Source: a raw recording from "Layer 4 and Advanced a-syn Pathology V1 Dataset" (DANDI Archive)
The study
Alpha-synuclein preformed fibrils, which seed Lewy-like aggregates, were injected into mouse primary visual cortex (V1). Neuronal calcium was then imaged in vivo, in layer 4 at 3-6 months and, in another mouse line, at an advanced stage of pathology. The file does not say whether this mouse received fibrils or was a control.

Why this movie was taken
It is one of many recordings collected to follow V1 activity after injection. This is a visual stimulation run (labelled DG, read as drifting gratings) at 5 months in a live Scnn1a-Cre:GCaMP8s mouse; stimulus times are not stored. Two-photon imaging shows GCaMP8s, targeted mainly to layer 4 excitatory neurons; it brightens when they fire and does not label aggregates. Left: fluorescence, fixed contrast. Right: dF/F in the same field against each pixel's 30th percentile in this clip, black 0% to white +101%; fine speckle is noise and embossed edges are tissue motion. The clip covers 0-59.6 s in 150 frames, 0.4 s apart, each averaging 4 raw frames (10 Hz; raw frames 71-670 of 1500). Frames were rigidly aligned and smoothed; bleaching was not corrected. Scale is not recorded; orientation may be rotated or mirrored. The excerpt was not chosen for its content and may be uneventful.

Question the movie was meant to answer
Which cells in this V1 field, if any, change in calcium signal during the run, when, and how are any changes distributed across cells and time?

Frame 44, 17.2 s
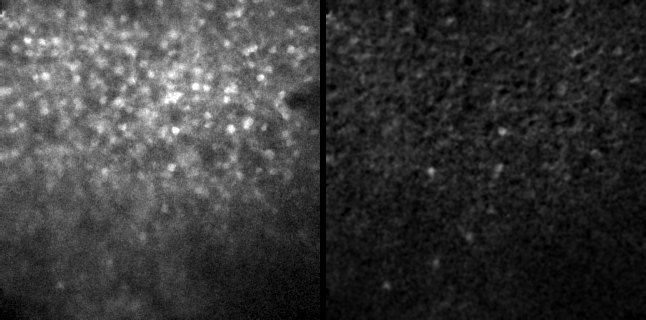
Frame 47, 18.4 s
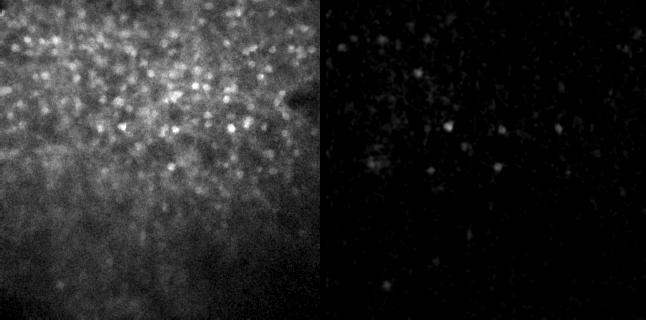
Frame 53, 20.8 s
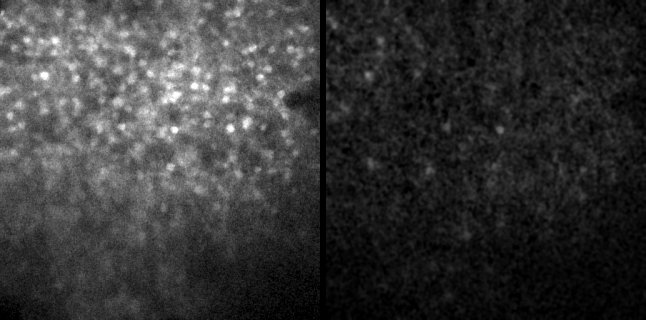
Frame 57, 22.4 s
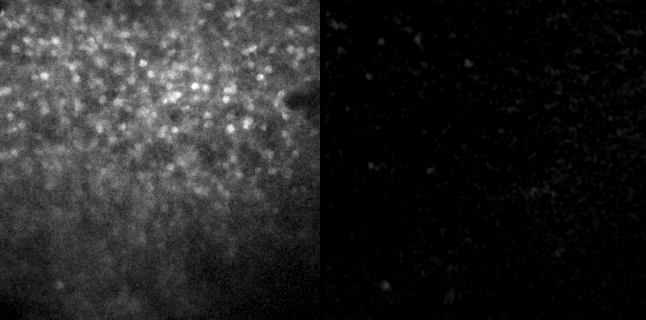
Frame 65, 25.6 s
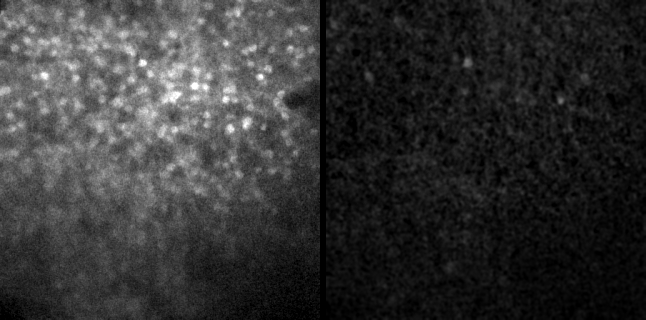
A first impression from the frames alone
Field-wide neuropil signal falls on a 4 s rhythm while stable somata keep their contrast. Falls of roughly 6-15% recur at one phase of a 4 s cycle (14.4, 18.4, 22.4, 26.4, 34.4, 38.4, 42.4, 50.4, 54.4 and 58.4 s); adjacent sheets such as 22.0 to 22.4 s show the abrupt drop. Stable somata lose only about 5% or less of their contrast, which argues against defocus or a laser change. The rhythm outlasts the waning of somatic activity, so the population may follow the stimulus in its neurites, or in out-of-focus tissue, more reliably than in its somata. Display light entering the detector remains an alternative, though proportional dimming of dim tissue argues against it.

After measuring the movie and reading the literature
Brain background glow follows a four-second rhythm
In this patch of mouse visual cortex the diffuse glow between nerve cells rises and falls about every four seconds, probably with the visual stimulus; the cell bodies taken together follow the same beat, and this kind of response is already known.

The cause could not be tested directly: no stimulus times are stored, and a substitute test, whether the beat has one phase counted from run start, was not significant across six movies (p=0.30). What follows is an observation with an inferred cause.

Layer 4 tissue in this field of mouse visual cortex brightens and dims as a whole every 4.0 s (p=0.003). All 64 squares of the field move in phase, and 12 of 15 cycles match the average of the others. The reader's ten falls are real, at 8-16%, but two omitted cycles fall by only about 3%, and the beat is absent for the first 12 s. It is clear in three of five other movies, borderline in one and absent in one, making four of six movies and three of four mice.

Optics explain it less well than calcium does. The swing scales with local brightness, and a dark vessel-like patch moves 0.43 times as far as its surround, whereas light from the display would add one step everywhere. In the main movie stable cell bodies lose 2.4±0.7% of contrast while the surround loses 10.5±0.8%; a simulated laser change gives a slope of 1.04 against 0.05 measured. This is weaker elsewhere: slopes of 0.20-0.48 in the other movies, and cells were chosen for stability. The vessel-like patch also changes by the same fraction as tissue, so much of the signal may be scattered or out-of-focus light, and in-plane neurites are not shown. Axial movement remains untested.

Cell bodies take part. Thirty-nine of 199 carry the beat in their local contrast, against 0-8 at control frequencies, and 34 of these are in phase with the background. Summed somata match the template in 14 of 15 cycles, neuropil in 12, so greater reliability of neurites is not supported in this movie. On the other side, small neuropil patches beat single cells in all six movies, and neuropil beats summed somata in three others, one marginally; pooled haze would do this. The early burst of bright cells came before the beat, so the beat does not outlast its somatic counterpart.

Averaging four frames would strongly attenuate a faster signal that could fold to this period (10-12% left), so processing is an unlikely source.

The dataset record is silent and no source paper was found. Strong, reliable neuropil responses to gratings are in print (PMC5519560), as is a layer 4 Scnn1a-Cre neuropil response that grew while somatic responses fell (PMC6971207). Only the setting is new.

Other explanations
Focus or axial movement tied to stimulus or behaviour (about 7%). FOR: projected image contrast co-varies with neuropil, r=0.71-0.86, though soma activity predicts this too. AGAINST: XY shift uncorrelated in main (r -0.11 to 0.11); stable contrast changes little. Axial motion itself untested.

Laser or detector gain cycling (about 5%). FOR: all 64 squares share one phase; the fractional change is nearly constant, even in a vessel-like patch. AGAINST: simulated gain gives a stable-contrast slope of 1.04±0.08; measured 0.05 in main. But a slope of 0.48 in 8975 leaves room for a part there.

Blood absorption (about 4%). FOR: could be stimulus-driven and proportional. AGAINST: should dim somata alike; falls complete in 0.4-0.8 s. Not directly tested.

Display light reaching the detector (about 3%). FOR: would leave contrast alone. AGAINST: it should add one step everywhere; slopes run 0.32-1.71, lumen/ring step ratio 0.25-0.69 in six movies. A minor part is not excluded.

Spontaneous or arousal rhythm (about 3%). FOR: no significant common phase, one movie without it. AGAINST: period near 4.0 s in three mice.

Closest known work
Nearest: PMC5519560 (opened). SAME: two-photon V1 with moving gratings; neuropil responses strong and more reliable than neighbouring cells (Fano factors 5-20 times smaller). DIFFERS: layer 2/3, OGB and GCaMP6s, no fibrils, known stimulus times.

PMC6971207 (opened). SAME: Scnn1a-Cre layer 4; neuropil response grew with stimulus familiarity while somatic responses fell and adapted within a session. DIFFERS: one-photon prism endoscope, GCaMP6f, phase-reversing gratings.

PMC6984806 (abstract only): out-of-focus fluorescence grows with two-photon depth. PMC8643497 (abstract only): cortical dysfunction after striatal fibril seeding; neuropil not checked.

Left as new: only the GCaMP8s layer 4 two-photon setting and the 4 s period in these files; no new biology.

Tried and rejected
Uniform light leak: rejected as main cause. Gain change: rejected for the main movie with a simulated positive control; less firmly for 8975. XY motion: no correlation in main. Neuropil more reliable than summed somata: fails in main. Rhythm outlasting somata: fails. One common trigger phase: not significant; an earlier version of this report leaned on it and that is withdrawn. Dark level off by 15 units: amplitude stays 2.7-3.4%. Processing: averaging 4 raw frames could fold a 2.25 or 2.75 Hz signal to 0.25 Hz but keeps only 10-12% of it, so this is unlikely though not testable here; contrast clipping is 1% black and 0.1% white pixels; the dF/F panel was not used for amplitudes; the clip shows 15 of 37.5 cycles. Not done: stimulus alignment, direction tuning, shutter-closed frames, direct axial-motion test.

